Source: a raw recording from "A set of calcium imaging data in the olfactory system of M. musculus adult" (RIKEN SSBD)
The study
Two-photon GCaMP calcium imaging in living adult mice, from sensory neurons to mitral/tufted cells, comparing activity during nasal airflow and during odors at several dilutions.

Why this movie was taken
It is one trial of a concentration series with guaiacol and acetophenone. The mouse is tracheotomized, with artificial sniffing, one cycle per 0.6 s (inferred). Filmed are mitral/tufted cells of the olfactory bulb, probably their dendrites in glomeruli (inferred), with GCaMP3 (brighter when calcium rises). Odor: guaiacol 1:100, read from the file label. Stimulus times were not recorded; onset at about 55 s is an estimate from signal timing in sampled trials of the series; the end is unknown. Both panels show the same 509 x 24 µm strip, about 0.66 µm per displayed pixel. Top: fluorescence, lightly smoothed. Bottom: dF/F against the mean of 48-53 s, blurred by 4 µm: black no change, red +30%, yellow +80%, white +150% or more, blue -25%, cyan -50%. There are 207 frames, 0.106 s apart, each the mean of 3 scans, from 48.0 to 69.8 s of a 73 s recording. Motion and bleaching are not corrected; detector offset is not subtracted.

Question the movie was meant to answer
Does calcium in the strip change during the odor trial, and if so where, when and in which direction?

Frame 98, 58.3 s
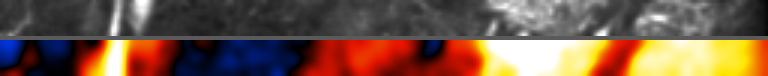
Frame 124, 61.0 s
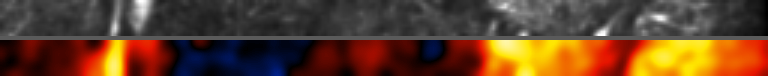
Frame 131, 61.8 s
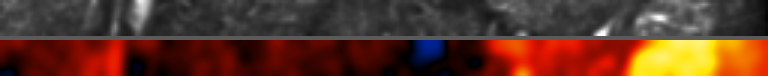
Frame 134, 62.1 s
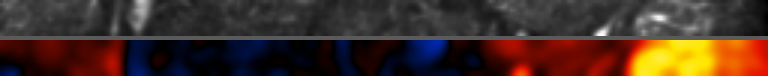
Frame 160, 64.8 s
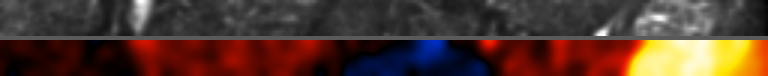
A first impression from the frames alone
One glomerulus runs down during the odor, then rebounds and stays active for about 8 s after its neighbour falls. Seen: GCaMP3 crests fall from about 147% at 58.1 s to 87% at 60.4 s, climb to about 135% at 64.7 s while the first territory is near rest, and are still about 86% at 69.5 s, with sniff-locked swings throughout. Established: GCaMP3 decay takes well under a few seconds, so indicator kinetics cannot produce a rise or a plateau this long. Inference: this looks like a high-affinity input over-driven at 1:100 (depolarization block of axons, or presynaptic inhibition) that recovers as odor thins. The smooth ramp over about four sniffs and the preserved pulse favour a concentration passing back through an optimum. Release from a neighbour's inhibition remains possible. If it is over-drive, this glomerulus reports concentration non-monotonically in time and outlasts the stimulus.

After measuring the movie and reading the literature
Glomerulus fades during strong odor, revives after it
In one trial in one mouse, a patch of the smell-processing brain faded while strong guaiacol was on, then revived and kept pulsing with each artificial sniff for at least 8 seconds after its neighbours had gone almost silent, and it did this in none of four other trials with 81-fold weaker guaiacol or another odor.

The event occurs in 1 of 5 movies, in one territory of one mouse, and no repeat at this dose was available. Its cause was not tested.

What is seen: guaiacol 1:100 drives a patch of mitral/tufted dendrites to sniff crests of 312% dF/F. Crests sink to 150% by 60.4 s. When the neighbouring glomerulus and a bright dendrite start to fall at 60.7-60.9 s, the patch turns upward, crests at 231% at 64.7 s and is still at 147% at 69.5 s, near the end of the excerpt. The first reader's shape is right; the starting value was clipped by the colour scale, so the run-down is deeper and starts about 1.5 s earlier. The same processes light up before and after (correlation 0.93) and static features move under 0.4 um. Motion in the plane, saturation, repeated frames and averaging of three scans do not explain it.

In four other trials the patch responds but does not rebound. Its late-to-peak ratio is 0.47 here, 0.93 for guaiacol 1:8100 and 0.74-0.96 for acetophenone. This ties the combination to the one strong guaiacol trial; two doses cannot establish a dose curve.

The rebound keeps a sniff-locked pulse of 24-28%, against 7.6% at rest. Its phase is -37 to -43 degrees for about 5 s, like the strong-odor phase (-42 to -58) and unlike rest (+29), then -22, between strong and weak (1:8100, -5 to -13). I infer that drive still arrives through the nose and is declining. Acetophenone phases stay near rest, so this phase is not a general odor mark.

Measurements against the simple over-drive account: of 24 responding patch-trials 9 ran down by half or more, and 7 of those 9 did not rebound. G1 responds to 1:8100 as strongly and one frame sooner, yet is at 16% after 1:100, so lingering odor alone must spare it. I therefore put over-drive with recovery at about 50%, with block, adaptation and presynaptic inhibition not separable. Release from inhibition by unseen glomeruli or an after-discharge stays at about 27%; G1 itself is not the brake, being equally active at both doses. A valve leak cannot be excluded without a stimulus record.

The source paper could not be read and may plot this trial. The nearest paper opened, PMC11908152, shows mitral/tufted glomeruli that fall at high concentration across trials; what remains is the dip and slow rebound within one trial. A repeat across guaiacol dilutions with an odor trace and axon imaging would decide it.

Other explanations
1. Circuit after-discharge or release from inhibition by glomeruli outside the strip, about 27%. For: the turn coincides with offset; G2 goes 9-21% below baseline after the other four trials, so it can be suppressed. Against: G1 peaks alike at 1:8100 and 1:100 (348 and 379%) without run-down of G2 at 1:8100, so visible G1 alone is not the brake; slow climb and strong sniff-locked pulse. These weaken it but do not exclude it.
2. Receptor-specific prolonged sensory-neuron activity, about 14%. Fits the G2-specific tail and G1's silence; needs a separate cause for the dip.
3. Second odor pulse or valve leak, about 6%. G1 and the dendrite end at about the usual times, so a leak would have to be too weak for G1. No stimulus record.
4. Motion, defocus, saturation, indicator kinetics or data handling, about 3%.

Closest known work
Nearest opened: PMC11908152 (passages). Same: mouse mitral/tufted glomeruli whose response rises then falls with concentration, mostly the more sensitive ones, explained by inhibition. Differs: across separate trials; the authors say the decrease is not rapid adaptation to the stimulus. The passages read describe no rebound. Left as new: dip and slow rebound within one trial, at odor end.
PMC6045664 (passages): Ano2 limits mouse sensory-neuron output at high odor, by proposed Na+ channel inactivation. Same candidate mechanism; no dip-and-rebound in passages read.
PMC3578271 (passages): transient offset calcium responses in single juxtaglomerular cells. Same timing at odor end; differs in cell type and duration.
PMC6597857 (passages): mitral/tufted responses outlasting sensory input within a sniff; differs in time scale.
PMC5890244, PMC9352350 (passages): sensitivity data, nothing on this. PMC4585128 (opened): glomerular habituation, no match to after-odor terms.
Leads from memory, not read: Patterson, Lagier and Carleton 2013, odor afterimage (id tried); Tadres et al. 2022, depolarization block in Drosophila (guessed id).

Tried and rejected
Amplitudes from the colour panel (clipped). Shift and defocus. Repeated frames. G1 as sole inhibitor. Resting-airflow phase as the source of the pulses. 'Run-down leads to rebound' as a general rule: fails in 7 of 9. An automatic rebound count above 25% returned 3 of 24; the third (G2 in 1:8100, 29%) is the falling tail of the response, which the trace shows declining to below baseline, so I count 2 (G2, G3 of this trial). First registration script failed and was rewritten. Guaiacol 1:300 file requested by guess, refused.
Data handling: each frame averages 3 scans (0.106 s) with light spatial smoothing, which can blunt single-sniff peaks but cannot make a 4-s dip or 9-s return; no projection over depth is used. The 24 um strip shows only part of each glomerulus, and the excerpt stops at 69.8 of 73 s with G2 still active, so the end of the tail is unseen. Missing offset subtraction scales percentages, not the shape.

